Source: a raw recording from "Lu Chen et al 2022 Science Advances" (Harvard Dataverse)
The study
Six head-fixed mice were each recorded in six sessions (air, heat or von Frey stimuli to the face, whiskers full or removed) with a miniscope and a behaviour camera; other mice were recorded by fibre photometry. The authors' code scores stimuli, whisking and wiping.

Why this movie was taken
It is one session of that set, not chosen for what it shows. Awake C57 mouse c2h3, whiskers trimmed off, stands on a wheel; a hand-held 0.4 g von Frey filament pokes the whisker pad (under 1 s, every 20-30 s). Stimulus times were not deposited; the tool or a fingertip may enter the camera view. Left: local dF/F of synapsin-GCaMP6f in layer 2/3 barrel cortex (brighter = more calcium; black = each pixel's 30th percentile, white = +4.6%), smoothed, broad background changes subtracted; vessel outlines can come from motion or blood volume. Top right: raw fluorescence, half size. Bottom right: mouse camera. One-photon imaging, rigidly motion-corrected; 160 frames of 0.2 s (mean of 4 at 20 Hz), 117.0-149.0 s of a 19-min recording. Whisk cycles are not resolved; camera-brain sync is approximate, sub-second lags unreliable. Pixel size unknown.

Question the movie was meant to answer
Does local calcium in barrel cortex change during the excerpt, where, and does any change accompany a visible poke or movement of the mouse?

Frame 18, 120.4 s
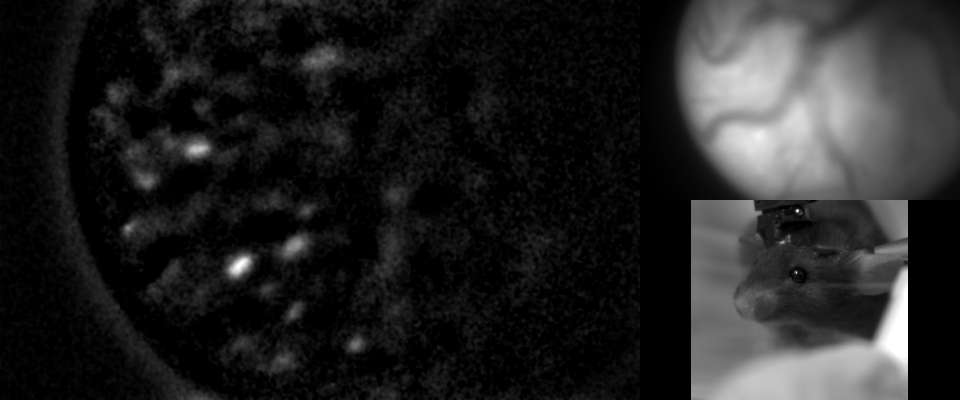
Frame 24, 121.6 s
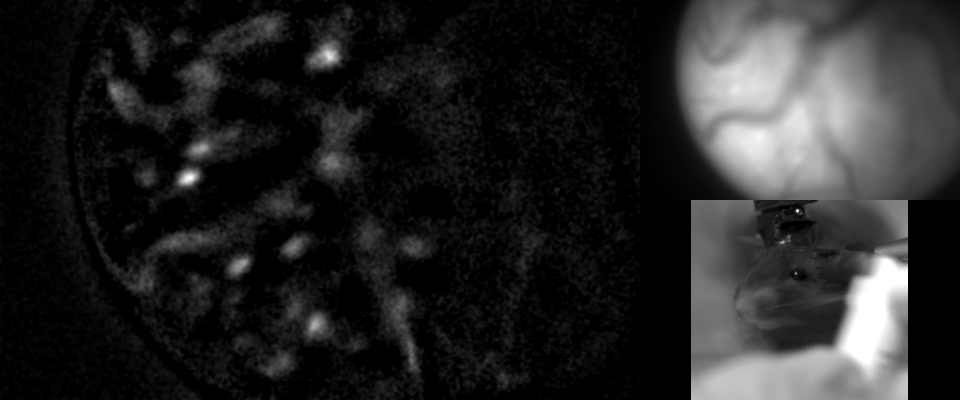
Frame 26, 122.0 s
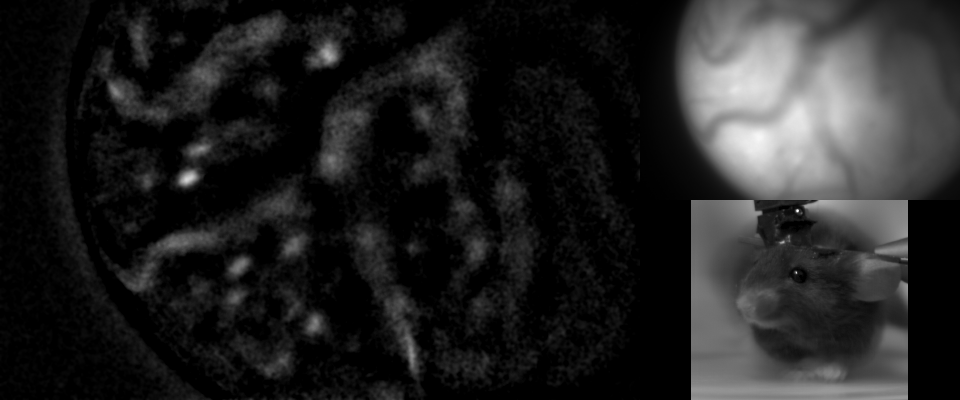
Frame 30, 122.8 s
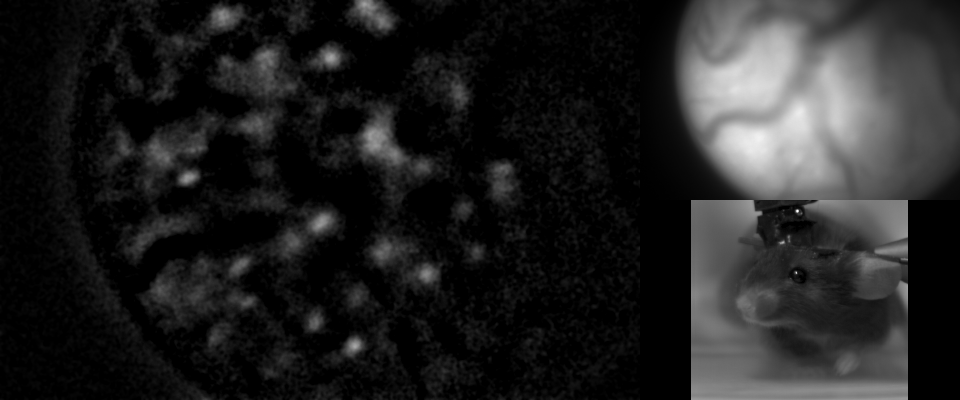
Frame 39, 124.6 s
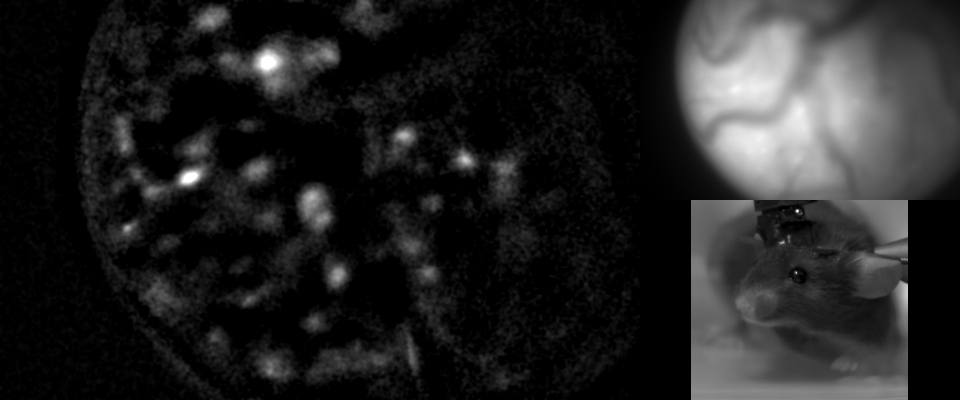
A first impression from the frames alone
Both flinches come with an abrupt diffuse fluorescence rise under the sparse foci. Seen: raw fluorescence steps up within about 0.2 s of the first flinch (earlier notes: about 10% in the dim half, 3% in the upper bright half) and subsides over one to two seconds. A smaller rise, mainly in the dim half, accompanies the second flinch. Resuming stepping after rest (about frame 80) brought no such step. Curved bands appear in the dim half at both flinches (frames 26 and 128), in a broadly similar place. Inference: calcium summed from many out-of-focus cells and neuropil, driven by the poke or startle, would fit. So would a brief axial or tilting brain movement. Dilation is an unlikely cause of the onset, because it is slower and would darken the field.

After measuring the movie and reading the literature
Brief diffuse cortical glow after some facial pokes
After some pokes to the face that make the mouse flinch, the imaged patch of touch cortex briefly glows brighter, in this mouse mostly on one side, but whether that is nerve-cell activity, brain movement or part of a slow blood-related brightness rhythm cannot be settled from these recordings.

The tests that would settle the cause were not possible: there is no calcium-independent channel, no axial-motion measure and no matched startle without a poke. What follows is what is seen, then what is inferred.

Seen. When the filament is pushed into the whisker pad of mouse c2h3 the mouse flinches. At the first poke the raw field brightens within two frames, 8.7% in the dim third and 5.9% in the bright third, the steepest rises of the movie, and fades over about 1.2 s. At the second the whole field was already climbing and its rise is ordinary. Both pokes share an extra brightening of the dim half; the three largest dim-minus-bright jumps fall at frames 25, 26 and 128.

The first reader missed that the field swings by about ±5% roughly every 3 s; the upswing mapped is vessel-shaped, suggesting blood volume. Part of each step probably belongs to that rhythm. Vessel darkening about 2 s after both pokes and after unprovoked stepping is a separate event.

Across three mice with visible filament pokes, 3 of 6 are followed by a rise beyond the 95th percentile of event-free windows; one goes the other way. A looser test gives 5 of 6. The one-sided excess appears at 2 of 6, only in c2h3. Of 18 poke-free movement bursts 1 rises that much, but they are weaker than the flinches.

Inferred. Calcium summed from many out-of-focus cells is my preferred reading at poke 1, at about 60%. The glow outlasts the visible motion; vessels and field edge shift by about 0.2 px or less; shift with defocus explains a fifth of the map. I first leaned on cell-sized spots appearing in the zone at frames 27-29. Under a fair null they are marginal: 9 sites, matched by 4.3% of windows on that side, ordinary over the whole field, and absent at poke 2 and in the other mice. Axial or tilting movement therefore stays a serious rival, about 25% at poke 1 and 40% at poke 2, where the rise follows the motion burst.

A summed S1 response is expected: noxious whisker-pad stimuli drive barrel and dysgranular cortex (PMC9243138) and one-photon light averages columns and depths (PMC7647397). GFP alone can brighten about 1% at movement onset (PMC12119086). The source paper could not be opened. Touch, pain and startle cannot be separated, because poke and flinch coincide. A real event at poke 1, of untested cause and low novelty.

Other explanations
1. Axial or tilting brain movement (about 25% poke 1, 40% poke 2; pure axial motion not excluded). For: onset with the flinch; motion-type terms without a constant take up 48% (poke 1) and 41% (poke 2) of map energy; poke-free bursts are too weak to serve as a control. Against: small lateral shifts; outlasts motion at poke 1; 1 of 18 poke-free bursts shows a rise above the 95th percentile.
2. Blood volume or vasomotion (about 10% as sole cause; likely contributor, especially the bright half at poke 2). For: 0.34 Hz swing as large as the steps, with a vessel-shaped map. Against: poke 1 onset is about twice as fast as any other upswing and its map is not vessel-shaped. Vessel contrast peaks at frames 34, 92 and 136, about 2 s after both pokes and after step resumption, and is a separate event.
3. Illumination shift through motion correction (under 5%): edge position and dim-minus-bright r=0.12. In c2h5 r=-0.42, which I cannot explain.
4. Stray light from the white tool (under 3%): in view from frame 18, no rise until 24, persists after it leaves. Pixels outside the aperture do rise slightly (2.8 to 3.4 counts), consistent with scatter but not diagnostic.
5. Curved bands: contours made by background subtraction at the patch edge (about 85%, inference).

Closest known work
Nearest: PMC9243138 (Osaki 2022; opened, passages read): noxious heat and a 10 g von Frey on the whisker pad drive multiunit activity in barrel field and adjacent dysgranular zone, the latter more for noxious input. Same: noxious whisker-pad stimulus, mouse S1. Differs: electrodes, not diffuse fluorescence. What is left as new: only the one-sided diffuse rise at 2 pokes of one mouse.
PMC7647397 (Waters 2020; passages read): widefield GCaMP light averages depths and several columns. Same: explains diffuse glow. Differs: simulation.
PMC12119086 (2025; passages read): GFP alone rises about 1% at locomotion onset. Same: apparent brightening without calcium. Differs: smaller, V1/ACC, no pokes.
PMC7318612 (abstract only): axial motion artefacts in behaving mice. Differs: two-photon.

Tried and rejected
Claim from my first draft that the glow resolves into cells: a selection-matched null made it marginal, so it no longer carries the argument. The site traces in a check were picked for rising at frames 27-29. Vessel regression explains only 41%, 21% and 8% of tissue variance in c2h3, c2h6 and c2h5, a weak correction; after it, the same 3 of 6 pokes remain above the 95th percentile. Spatial ICA mixed events with the oscillation; not used. Displacement and defocus regression does not explain the uniform offset. Camera motion at pokes includes the moving tool, so it overstates mouse movement. A check failed on a syntax error and was rerun as 24. Projection, averaging, excerpting: the raw panel is not background-subtracted, so subtraction cannot make the rise, though it can make the curved bands. 0.2 s averaging blurs onset and could hide brief motion. A 32 s excerpt with two pokes cannot give a response rate; display scaling to 8 bits limits small dim-side changes.

